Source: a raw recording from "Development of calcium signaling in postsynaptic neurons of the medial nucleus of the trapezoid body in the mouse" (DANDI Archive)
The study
The MNTB is a relay of glycinergic neurons in the auditory brainstem, each driven by a giant glutamatergic synapse, the calyx of Held. Calcium was imaged in brainstem slices from mice aged one day to three weeks, spanning hearing onset at about day 12, while receptor agonists or trains of electrical stimuli were given.

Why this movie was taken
It is one recording of many, made to compare receptor calcium signalling across ages; it was not chosen for what it shows. NMDA, agonist of NMDA-type glutamate receptors, was applied to a slice from a postnatal day 14 mouse (sex not recorded). Dose and application time are not stored. Widefield GCaMP fluorescence brightens as calcium rises. Left: fluorescence, not bleach-corrected, fixed contrast. Right: smoothed dF/F against the first 40 s, roughly bleach-corrected using the last 40 s, so slow or lasting changes need care; black -5.2%, dark grey no change, white +15.5%. Motion is uncorrected: paired light and dark edges suggest movement, slowly darkening cells may be bleaching, bands or uniform shifts may be optical. Every second raw frame is shown, 4x4 binned: 100 frames, 0 to 595.1 s, about 6 s apart. Scale not recorded; the view may be rotated or mirrored.

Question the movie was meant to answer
Does calcium in MNTB cells change during the NMDA recording at this age, and if so, when, where and for how long?

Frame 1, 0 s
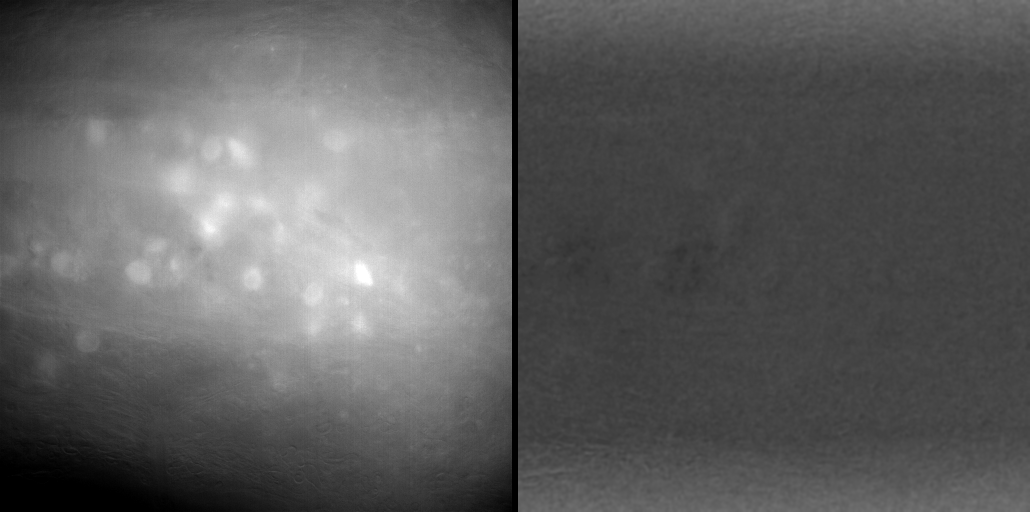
This slice holds the MNTB, whose round principal neurons turn the timed excitation from the cochlear nucleus into glycinergic inhibition of other auditory brainstem nuclei. Each neuron is driven by one calyx of Held, whose glutamate opens fast AMPA receptors and slower, calcium-permeable NMDA receptors. In other work, NMDA currents at this synapse shrink around hearing onset, leaving faster, AMPA-dominated transmission. At day 14, about two days after onset, the test is whether enough NMDA receptors remain to raise somatic calcium. Added NMDA bypasses the calyx's own release and can reach receptors beyond the synapse. At rest, magnesium blocks most of these channels, so any rise would depend on depolarisation too, and could include entry through voltage-gated calcium channels.

For now the neurons appear to be at baseline. A couple of dozen GCaMP-filled somata, many round and some blurred by depth, lie in a loose band within diffuse glow, probably from neuropil and out-of-focus cells. Their unequal brightness could reflect expression, focus or resting calcium, so the brightest cell need not be active. No soma stands out above baseline in dF/F; faint dips around two cell groups are too small to interpret, and the paler margins are probably optical.

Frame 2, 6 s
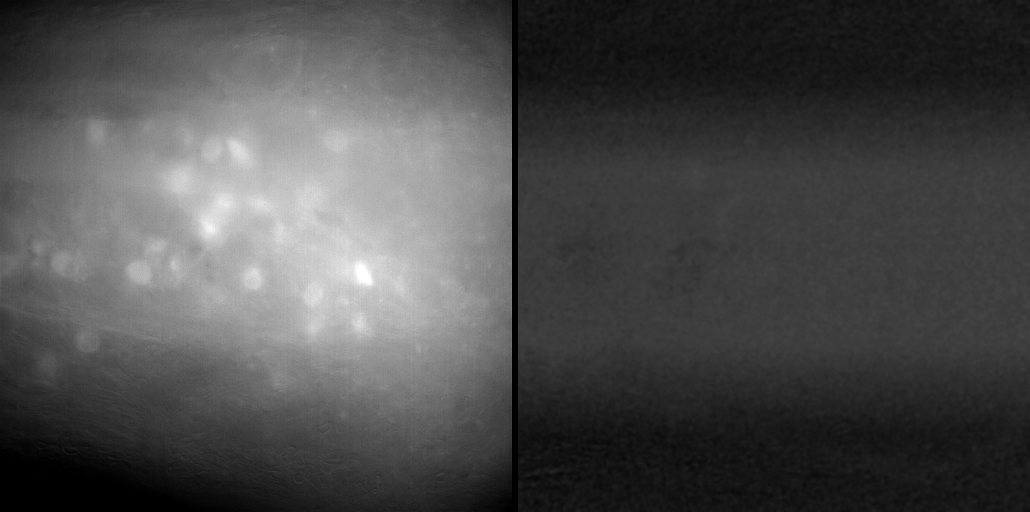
The MNTB neurons stay at baseline, with no soma rising in dF/F and the same cells keeping the same relative brightness in raw fluorescence. Nothing yet suggests that NMDA receptors are admitting calcium, though without a stored application time this may simply be the period before the agonist arrives. The quiet also gives no sign of large spontaneous somatic calcium transients in these two samples, although brief ones could fall between frames.

The margins of the field, pale before, are now darker than baseline in straight bands that cross tissue with and without labelled cells. A reversal this uniform within 6 s points to uneven illumination or readout rather than calcium falling in neuropil, so responses will have to be judged cell by cell against their surroundings. The faint dips around two cell groups persist, probably from a slight shift in focus or position relative to the baseline average.

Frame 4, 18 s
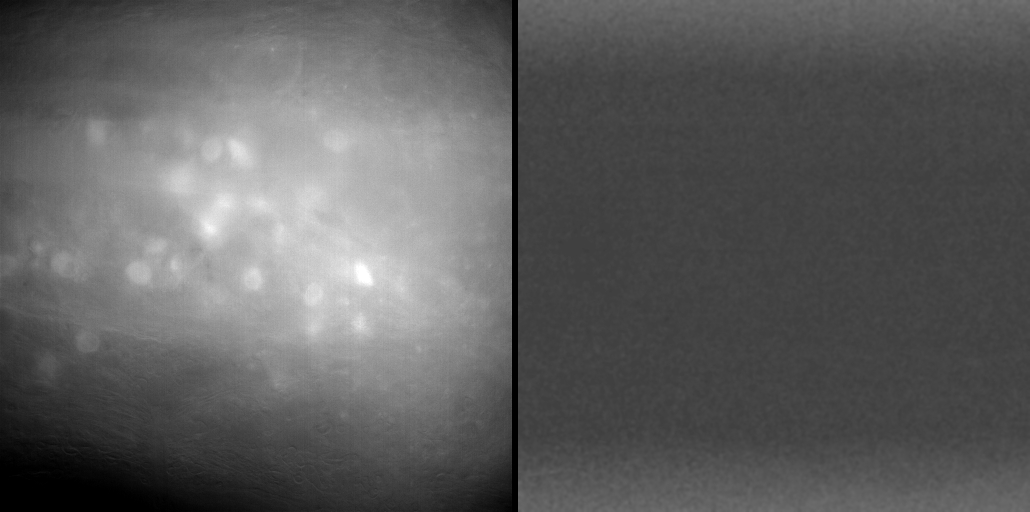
The MNTB neurons remain at resting calcium through 18 s: no soma rises above its surroundings in dF/F, and the same cells keep their relative brightness in raw fluorescence. Either NMDA has not yet reached the slice or any receptors it opens are not admitting enough calcium to register. Because these frames belong to the 40 s used as the reference, a steady calcium level would read as zero here, so this flat map shows stability rather than how high resting calcium is.

The faint dips around two cell groups weaken by 12 s and are gone by 18 s. That fits the tissue settling into its average position or focus; a tiny calcium rise in those cells cannot be excluded, but no soma-shaped signal supports it. The margins have swung from below to above baseline, again in bands that ignore cell boundaries, which strengthens the optical reading.

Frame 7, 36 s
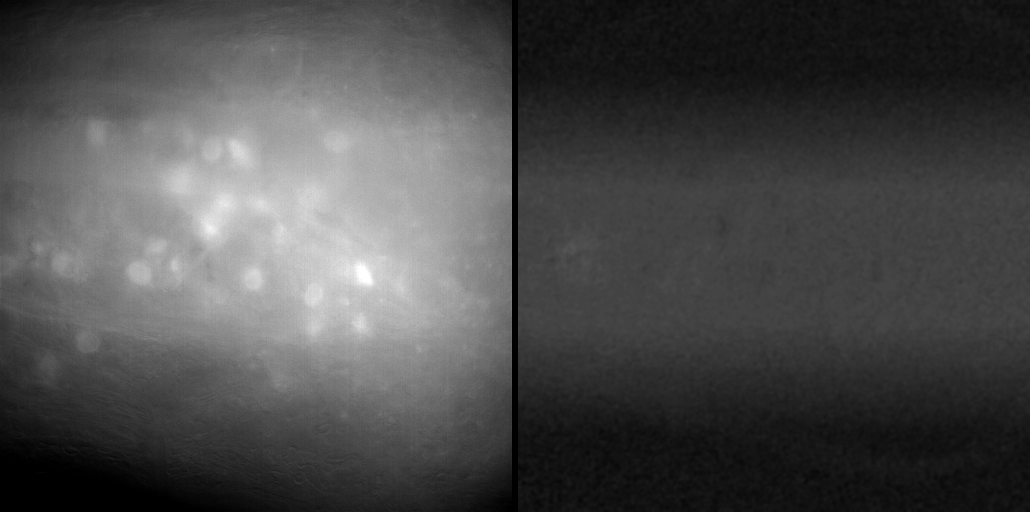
The MNTB neurons still show no clear calcium response, but one small group near the edge of the labelled band is now slightly above its surroundings in dF/F. The patch is faintly visible by 30 s and a little clearer at 36 s. It is diffuse, covering several somata and the tissue between them rather than filling one round cell body. It could be the first local calcium entry, perhaps in dendrites and neuropil that the agonist reached early, but slight movement or refocusing is at least as likely. Small dark marks appear over the same interval beside the central cluster and the brightest soma, as expected if bright cells shift slightly. A rise that grows and takes on the shape of somata would favour calcium.

The margins fall well below baseline by 36 s in straight bands, while cells within them keep their relative brightness. This is still the optical fluctuation, not a loss of calcium.

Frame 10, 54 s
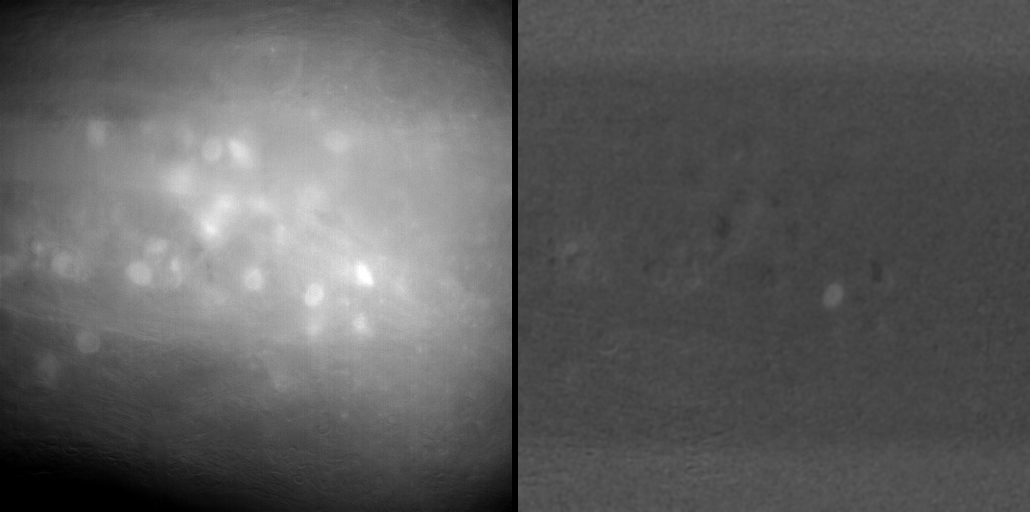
One MNTB neuron now raises its somatic calcium, the first convincing response in this recording. Its round cell body is only faintly above baseline at 48 s and clear at 54 s, a few percent in dF/F, and it also brightens in raw fluorescence. The signal fills the soma without a paired dark edge, so calcium entry explains it better than movement. The climb over at least two samples could be NMDA opening receptors, but it could equally be a spell of spontaneous firing that opens voltage-gated calcium channels. The second is perhaps likelier: in other recordings of this study in which an agonist worked, the widespread rise begins only around 150 to 170 s, and the application time here is unknown.

Its labelled neighbours, including the brightest soma, show no comparable rise. A lone responder fits one excitable cell firing on its own, or one with more NMDA receptors or a more depolarised membrane that relieves magnesium block.

The diffuse patch noted at 36 s has not grown into responding somata. Small light and dark marks strengthen there and around other cells, favouring slow tissue drift over early calcium entry.

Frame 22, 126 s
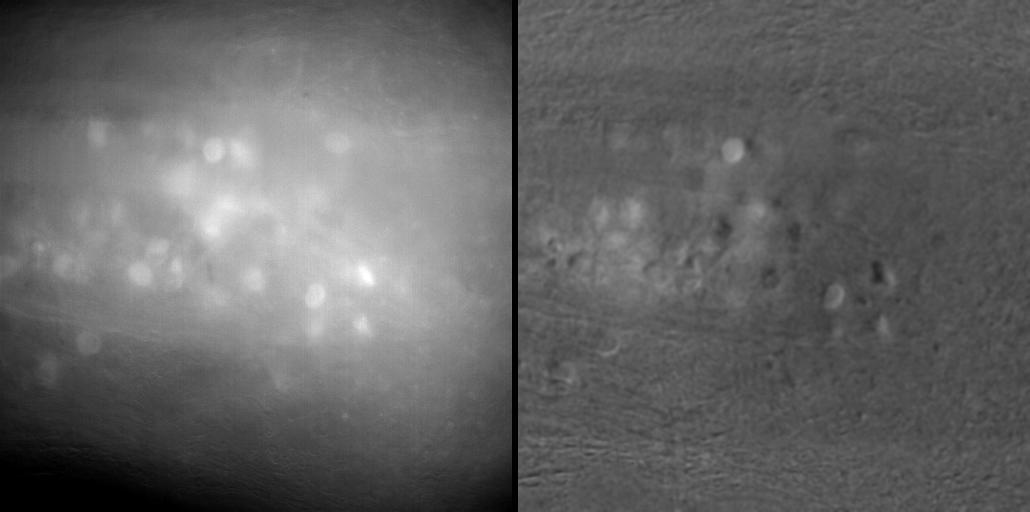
Calcium entry now involves a scattered subset of cells, and part of it starts together. Between 96 and 102 s a soma at the band's margin, a neighbouring pair, another cell near the field edge and the neuropil around the pair all brighten within one sample. The pair was barely visible at rest, so dim cells can respond too. The marginal soma loses more than half its rise by 108 s, while the pair stays raised. Another round soma climbs gradually from 102 s to become the clearest responder at 126 s, and diffuse signal keeps spreading through this end of the band.

Several neighbours and their neuropil rising within 6 s suggests a shared trigger, such as synchronous input or release of glutamate, more than NMDA reaching each cell separately. The brief rise in the marginal cell may be a burst of firing followed by calcium clearance. Comparable recordings respond widely only from about 150 to 170 s, so this event may precede the agonist, though the application time is not stored.

The first responder peaks at about 66 s and declines slowly, keeping more than half its rise at 126 s. Its crescent partly reflects drift, which also leaves paired edges on the brightest soma, where no calcium response is evident.

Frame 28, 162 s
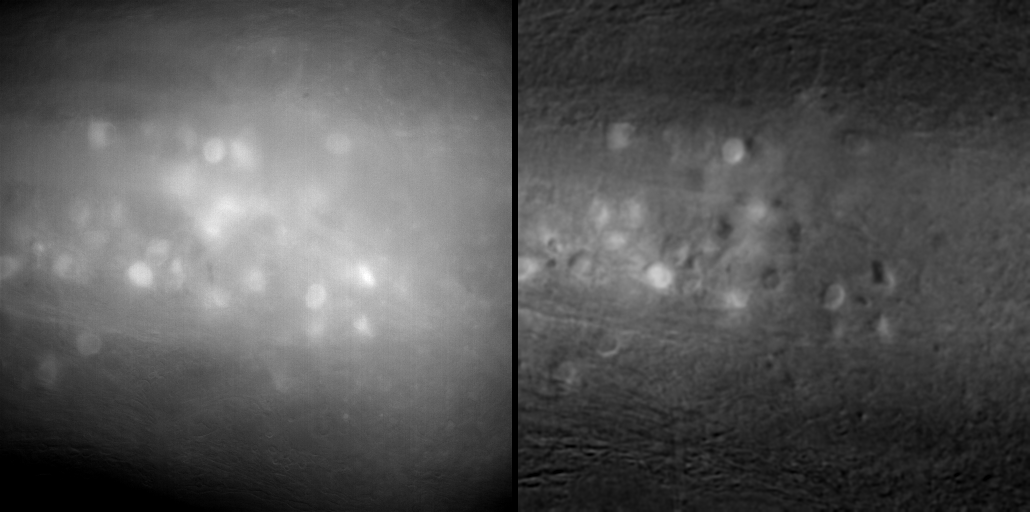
MNTB neurons are still being recruited, and the newest cells climb slowly and stay high. A large round soma, near baseline at 132 s, begins rising by about 144 s and becomes the strongest responder by 156 to 162 s, about 5% above the tissue around it. It also brightens in raw fluorescence and fills evenly, so drift cannot explain it. A soma farther along the same side of the band, at its edge, climbs from about 126 to 138 s. A cell at the field edge rises from about 144 to 150 s, and the marginal soma that flashed at 102 s begins a second, slower rise.

Such gradual, sustained rises suit NMDA-receptor current, probably amplified by voltage-gated calcium channels, outpacing calcium clearance. In comparable recordings the agonist response also begins at about 150 to 170 s, so these later rises are better candidates for NMDA than the events before them. In contrast, a cell outside the band brightens at 138 s and is largely back by 144 to 150 s, suggesting a burst.

The earlier pair remains raised. The leader at 126 s went on climbing to about 144 to 150 s and has only begun to ease. The abrupt dark margins at 162 s are optical, not falling calcium.

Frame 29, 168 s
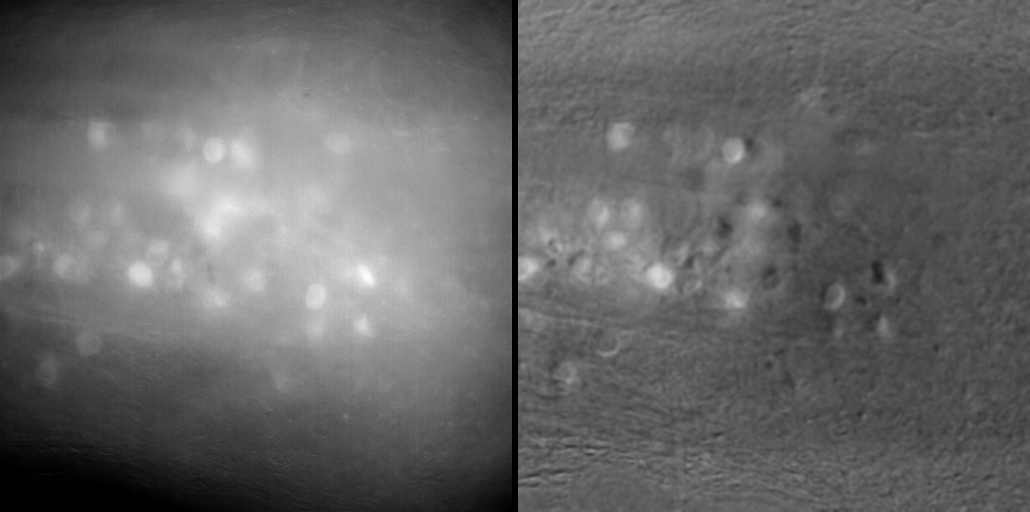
Several MNTB neurons go on raising their calcium over these 6 s, although no clearly new soma joins them. The cell at the field edge and the soma near the band's outer limit that flashed at 102 s each gain nearly 1% more than the tissue beside them. Their rise therefore stands apart from the optical recovery of the dark margins, and it continues a climb already under way. The outer soma is having its second calcium rise, so its first did not leave it refractory or exhaust its receptors.

The large round soma that rose from about 144 s remains the strongest responder with almost no further gain. Its climb may be levelling off, as expected if calcium entry through NMDA receptors and voltage-gated channels is now roughly matched by pumps, exchangers and mitochondrial uptake, though one interval cannot establish a plateau. The earlier pair and the soma that led at 126 s also stay above their surroundings, while many labelled neighbours still show no clear rise.

The crescents and paired edges on other somata are unchanged, consistent with persistent displacement rather than ongoing signalling.

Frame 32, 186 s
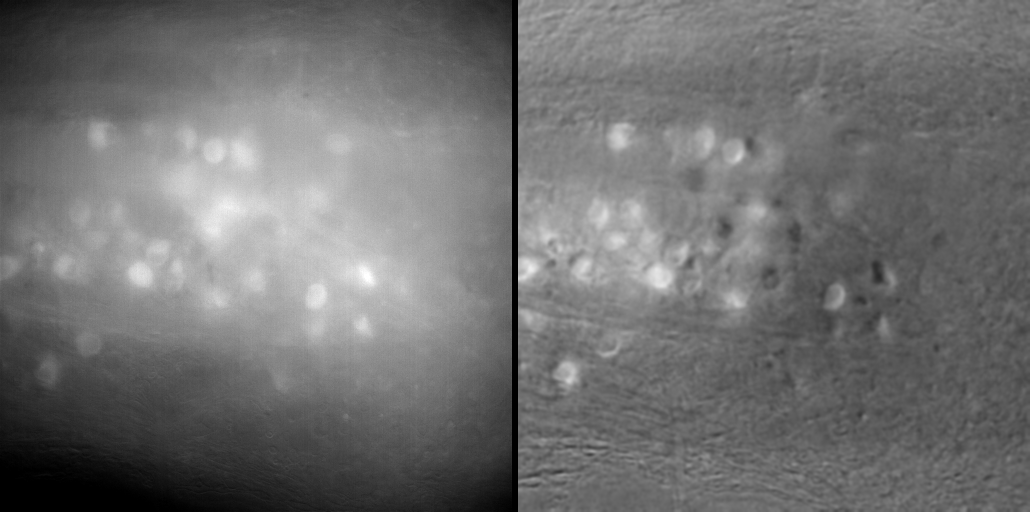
Recruitment quickens, and calcium now rises across the labelled tissue as well as in single somata. A round MNTB soma beside an already bright neuron starts to rise faintly at 174 s, is distinct by 180 s and stronger at 186 s. It also brightens in raw fluorescence, supporting real calcium entry. A cell outside the main band jumps between 174 and 180 s and is higher still at 186 s. The first responder, which had been declining since 66 s, rises a second time and about regains its first peak.

Between the somata, the neuropil at the end of the band with most responders gains about 2% in raw fluorescence over 168 to 186 s, while the unlabelled side of the field gains far less. That regional difference cannot be a uniform change of light. It fits dendrites and out-of-focus cells admitting calcium, as expected of an agonist bathing the tissue.

Several somata within the band rise more modestly, and a faint, diffuse patch appears deeper in the labelled region, perhaps an out-of-focus cell. The earlier pair holds, but the large round soma begins to lose its lead over its surroundings from about 180 s. Cells therefore differ in timing within a broad common rise. The pale margins remain largely optical.

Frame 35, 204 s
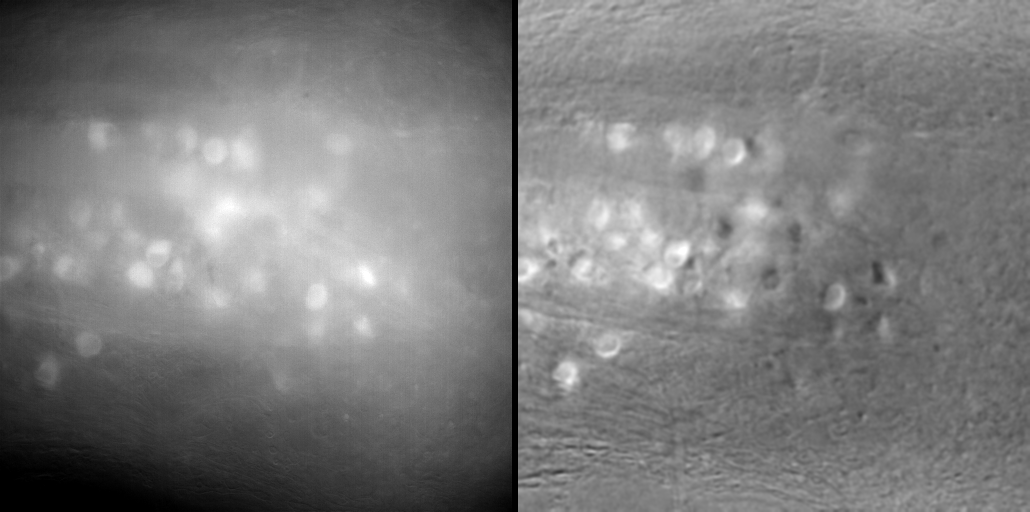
Recruitment continues while the leading cell relaxes relative to its neighbours. The MNTB soma next to the large round neuron, previously little more than an edge in dF/F, climbs from about 186 s and by 204 s rivals the strongest responders. It also brightens in raw fluorescence, so drift is not the main cause. Meanwhile the large round soma, which peaked at 162 to 174 s about 5% above its surroundings, is down to about 3% above them. Its own fluorescence stays nearly level while the tissue around it brightens, so its calcium may have stopped rising rather than fallen far. Receptor desensitisation, calcium-dependent channel inactivation or reduced firing could each hold it there.

The neuropil keeps brightening at the end of the band with most responders, and the rise now extends along the band, well beyond any change in the unlabelled side of the field. Outside the main band, the crescent on one soma fills towards a ring by 204 s, suggesting a calcium rise added to displacement. The diffuse, probably deep cell holds, and a dim soma beside a raised neighbour strengthens.

Adjacent neurons changing in opposite directions relative to their surroundings argue for cell-specific excitability and calcium handling, not just agonist arrival. The paler far margins remain largely optical.

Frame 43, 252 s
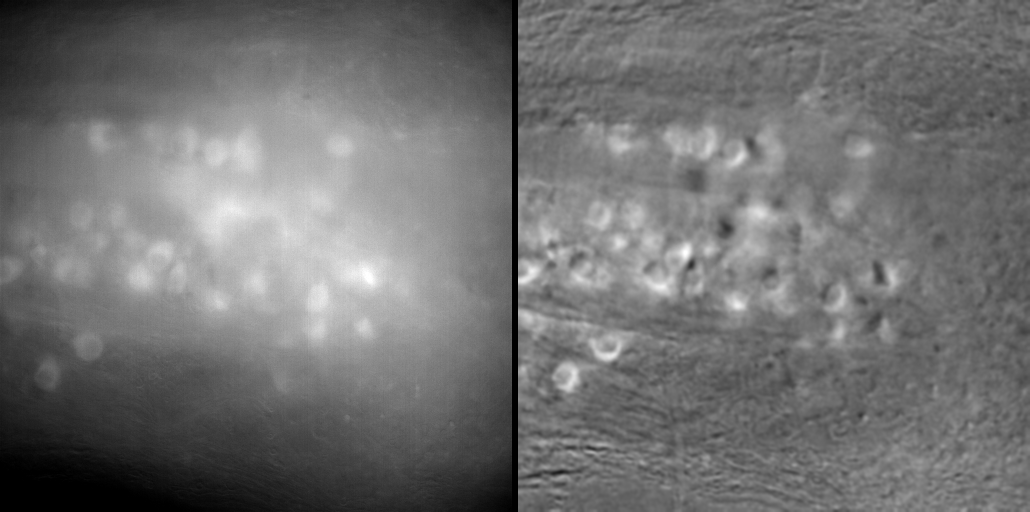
The response shifts along the nucleus: MNTB neurons that led it relax while new ones join toward the opposite, previously quieter end of the labelled band. Diffuse calcium signal follows the same path, having crested at the first end by about 204 s and gaining at the quieter end until about 240 s. The large round soma and its neighbour, which peaked at about 210 s, lose much of their filled signal by 252 s. Their remaining crescents partly reflect drift or refocusing, so the fall in calcium cannot be sized precisely, but clearance probably now exceeds entry as receptors desensitise or firing declines.

Meanwhile, an isolated soma at the band's edge rises from about 216 s, peaks near 234 s about 3% above its surroundings and has lost a third or more of that by 252 s. Another, just beside a bright neuron, climbs slowly from about 228 s and is still high at 252 s. A third, compact soma at the opposite edge, raised since about 138 s, keeps gaining. Outside the band, one ring-like cell peaks at about 216 s and fades. The order could reflect slow agonist penetration or gradual depolarisation relieving magnesium block. Several earlier responders remain above baseline, so the population response outlasts its individual peaks.

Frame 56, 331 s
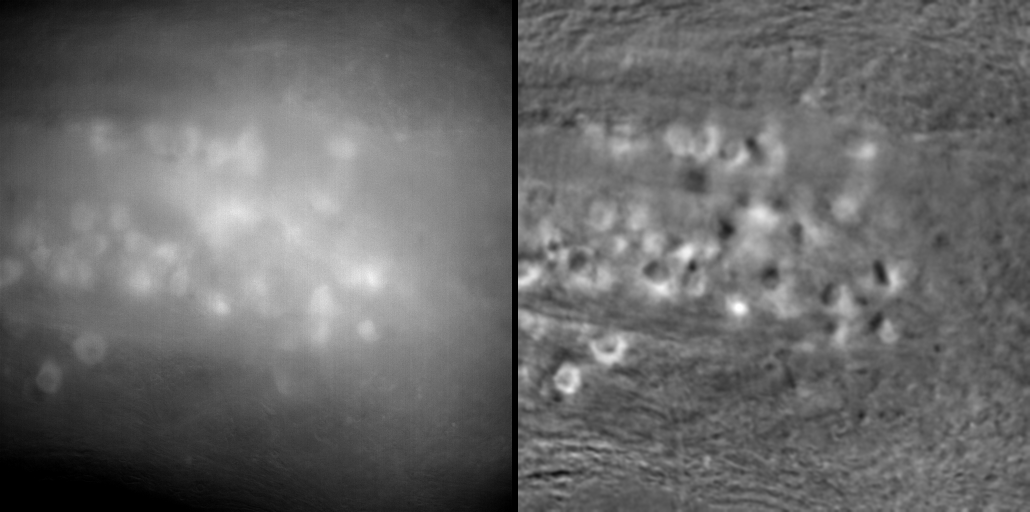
Recruitment fades: few MNTB neurons join, several that rose late lose signal, and only a reduced set still looks raised. The clearest gain is in a compact soma at the band's edge that has been climbing since about 138 s. It is still brightening at 331 s, but its spot also narrows by about a fifth between 252 and 331 s. Light summed over a wider area around it gains much less than its centre, so much of the late gain is probably the cell coming into focus on top of calcium already raised. A dimmer soma at the quieter end fills in gradually by 289 s and holds. Minutes-long elevation suits continuing receptor drive with incomplete clearance, although impaired calcium extrusion would look similar.

Several somata develop darker centres with pale rims. Their calcium may be falling, but some cells also look ring-like in raw fluorescence, as if a GCaMP-poor nucleus has come into focus, so this is not clean evidence of recovery. Somata shift farther at one end of the band than the other, which could be uneven drift or slight tissue swelling. The two raised cells outside the band persist as rings, so their lasting calcium level is uncertain.

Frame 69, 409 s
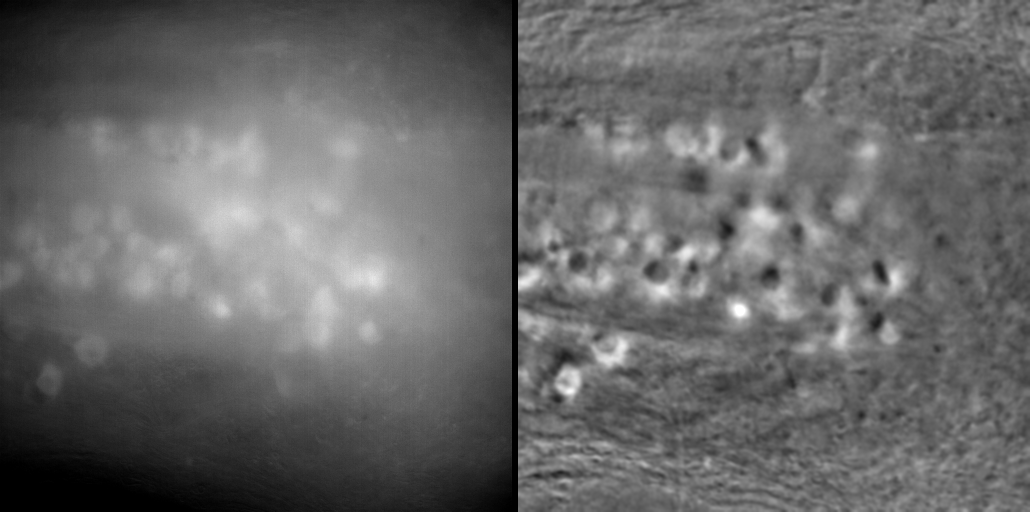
The MNTB neurons have settled into a nearly fixed state: over these 78 s no new soma is recruited, none clearly returns to baseline, and the bursts that came and went earlier are absent. The compact soma at the band's edge is the most distinct cell still raised. It stays evenly filled and stands out in raw fluorescence, and its total light above the surrounding tissue is level, so its calcium has probably reached a plateau. Persistent NMDA-receptor current could balance clearance in this cell, or its extrusion may be overloaded; its sharper focus now makes its calcium hard to compare with earlier frames. The pair that rose at 102 s also remains about 2% above its surroundings, though it is dim and blurred.

For most other cells, this steadiness says less. Their rims and dark centres keep the same shapes, and a few centres deepen slightly, which fits tissue that has shifted and stayed there as well as it fits lasting calcium change. The brief darkening of the margins at 355 s is optical, and nothing yet shows washout.

